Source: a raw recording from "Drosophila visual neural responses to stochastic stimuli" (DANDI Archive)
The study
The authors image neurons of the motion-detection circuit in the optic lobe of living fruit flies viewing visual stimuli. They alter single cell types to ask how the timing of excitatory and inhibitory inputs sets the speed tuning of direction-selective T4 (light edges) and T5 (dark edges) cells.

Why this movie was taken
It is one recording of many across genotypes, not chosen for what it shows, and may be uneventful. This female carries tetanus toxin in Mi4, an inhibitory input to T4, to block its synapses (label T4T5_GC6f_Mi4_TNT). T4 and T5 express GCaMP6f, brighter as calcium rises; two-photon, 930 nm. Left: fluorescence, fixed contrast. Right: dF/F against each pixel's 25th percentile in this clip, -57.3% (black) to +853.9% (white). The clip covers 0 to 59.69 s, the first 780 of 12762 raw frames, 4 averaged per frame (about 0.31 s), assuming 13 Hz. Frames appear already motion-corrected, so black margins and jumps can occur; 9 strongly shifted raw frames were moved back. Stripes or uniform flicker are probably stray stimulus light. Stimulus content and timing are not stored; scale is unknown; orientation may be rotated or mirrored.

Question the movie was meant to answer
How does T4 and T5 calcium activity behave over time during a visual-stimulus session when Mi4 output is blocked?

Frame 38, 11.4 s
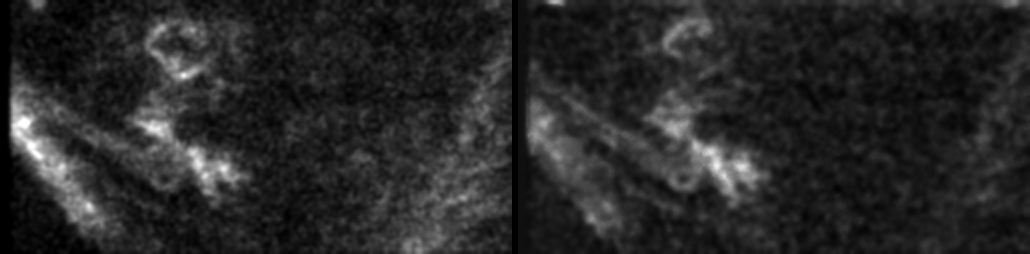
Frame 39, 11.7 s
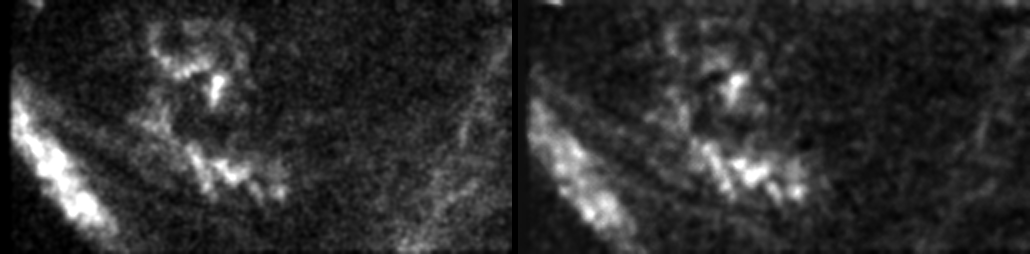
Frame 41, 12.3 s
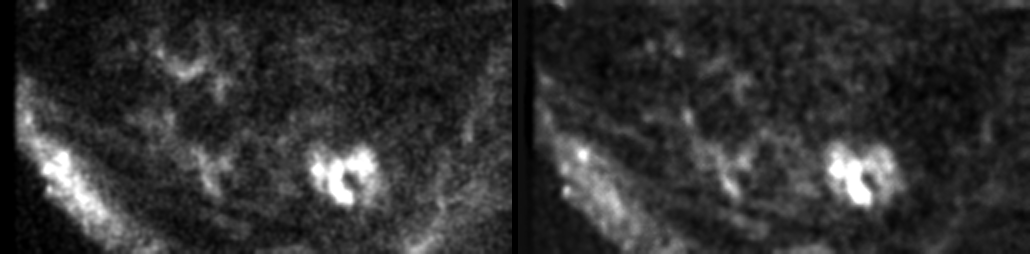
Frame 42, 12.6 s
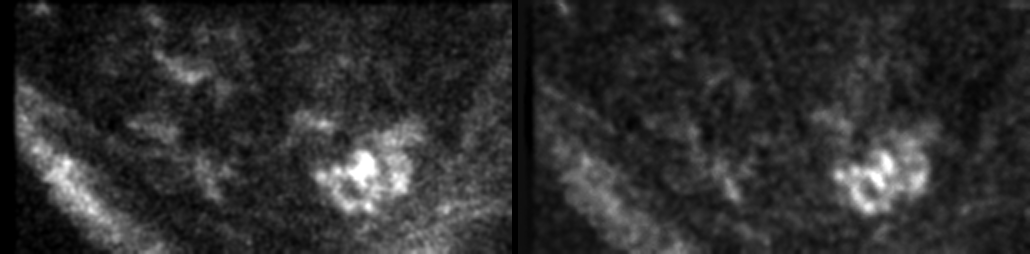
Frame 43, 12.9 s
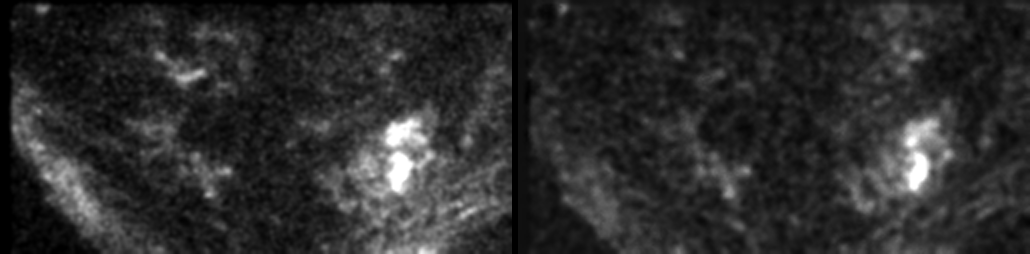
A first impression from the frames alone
Opposite sweeps use adjacent lanes, while brightening and darkening in one direction share a lane, despite Mi4 block. Seen: near-to-far activity (about 11-13.5 s and 23-25.5 s) mostly follows one lane, and far-to-near activity (33-36 s, 46-48 s) mostly follows a lane beside it. Established: T4 and T5 axons of one preferred direction share a lobula plate layer. Inference: the lanes are probably layers with opposite preferred directions, so some direction selectivity survives the block. The lanes are not perfectly separate on the near side, where the arc of neurites lights up during the near-to-far response and its neighbours light up during the reverse ones. That overlap could be null-direction leak, which loss of inhibition might produce, or simply a depth shift.

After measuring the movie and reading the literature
Opposite motion directions light separate neurite lanes
In one fly with tetanus toxin in Mi4 neurons, edges sweeping one way and then back lit two neighbouring strips of motion-neuron fibres, with bright and dark edges sharing a strip; this is the expected layout of the fly's direction layers, but the imaging depth also differed between the two directions.

The test that would settle this, comparing the two directions at matched depth, cannot be run: in this clip the brain sat at a different depth during forward and reverse sweeps. Conclusions are limited accordingly.

T4 and T5 neurons report moving light and dark edges. Axons sharing a preferred direction end in one of four lobula plate layers (established). An edge crossing and then returning should light one layer and then a neighbour in reverse order, with light and dark edges sharing layers.

All four sweeps in this fly fit. Stray screen light in another fly on the same timetable shows the order light, dark, light, dark. The lower-left band answers mainly light edges and is crossed in opposite order by the two of them; it is probably the T4 dendrite layer (inference). Mid-field, the first two sweeps run at rows 85-94 and the last two at 60-67. With lanes defined from dark edges, light-edge direction indices were +0.37 and -0.49; the reverse test gave +0.47 and -0.35. The observation holds, including near-side overlap.

Depth explains part of it at most, as far as can be measured. Landmarks beside the lanes move 0-1 px against a 25 px gap. Resting signal shifts in the direction that exaggerates the effect; correcting for it lowers the indices to +0.22/-0.26 and +0.34/-0.33 without changing any sign. 

Among five other flies, separation is clear in the Mi1 control, clear in one of two tests in the Mi4 RNAi fly, and a trend in the CT1 control; for light edges it was one-sided in all three. In the Mi1 and RNAi flies depth was stable between directions. Neither other Mi4-toxin fly showed it, but their reverse dark-edge responses were at noise. Survival of direction selectivity under Mi4 toxin therefore rests on one fly with one trial per condition.

The overlap is probably not lost inhibition: non-preferred responses are 0.34-0.46 of preferred for light edges and 0.36-0.49 for dark ones, although T5 has no Mi4 input listed. Layer mixing in one pixel fits both. Frame averaging and smoothing would blur lanes, not create them.

Survival is unsurprising: CT1 and C3 also sit on T4's null side, and a recent paper cites weak effects from blocking GABAergic inputs. The source paper could not be opened. This is the known layer layout seen in one manipulated fly; the effect of the manipulation is unmeasured.

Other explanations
1. Depth shift as the main cause, about 10%. For: depth tracks direction in this movie; resting signal above background falls in lane 1 (60 and 39 in A, 32 in B) and rises in lane 2 (12-15 to 27), which exaggerates the effect. Against: landmarks in the lane region move 0-1 px and the edge band 3-5 px, against 25 px; the index survives correction for resting signal. Resting signal is a rough proxy for depth, so this is not excluded.
2. Null-direction leak from lost Mi4 inhibition as the cause of the overlap, about 5%. Against: held-out non-preferred/preferred ratios are similar for light (0.46, 0.34) and dark edges (0.36, 0.49), and no Mi4 input to T5 is listed. Mixing of layers in one pixel and out-of-focus light explain both.
3. Stray light, under 2%: frame-wise background was subtracted and screen light would not pick opposite lanes.
4. Averaging, smoothing, the 60 s excerpt or registration, under 2%: four-frame averaging (0.31 s) and 1 px smoothing blur lanes together rather than part them; shifts were 0-7 px. The excerpt does leave only one trial of each kind, and a single optical plane hides the depth axis.

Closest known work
PMC5582866 (passages read), nearest: T4 and T5 of one preferred direction share one of four lobula plate layers (citing Maisak et al. 2013). Same layout in unmanipulated flies; it names blocking single T4 inputs as the next test. Left as new: only that the layout is visible in one fly labelled Mi4-TNT.
PMC13211874 (passages read): T4/T5 imaging with ON and OFF edges by layer; blocking C2/C3 raises null responses. It cites Strother 2017 and Braun 2023 for weaker effects when GABAergic inputs to T4/T5 are blocked, which fits survival here; different cells are silenced.
PMC7069908 (passages read): Mi4, CT1 and C3 all on the null side of T4, only CT1 on T5, so redundancy is expected.
PMC5047565 (passages read): four adjacent direction layers in T4/T5 terminals; gratings, no manipulation.
Strother et al. 2017 (Neuron) was not opened; known here only through the papers citing it.

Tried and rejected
Depth-matching by image correlation: no opposite-direction frames match, so I corrected for resting signal instead. Whole-image direction-index correlation in the other flies was weak: rho 0.05, 0.01, 0.19, 0.11 and 0.24, with torus p below 0.05 only in the Mi1 control, so held-out masks were used. In the Mi1 control the two light edges overlapped strongly (Spearman 0.64), and in other4, 5 and 6 one of the two lanes had a near-zero light-edge index (-0.03 to 0.10), so separation there is one-sided for light edges. The near-side overlap as Mi4 leak was rejected because dark edges show it too. The response at the clip's end was not analysed.

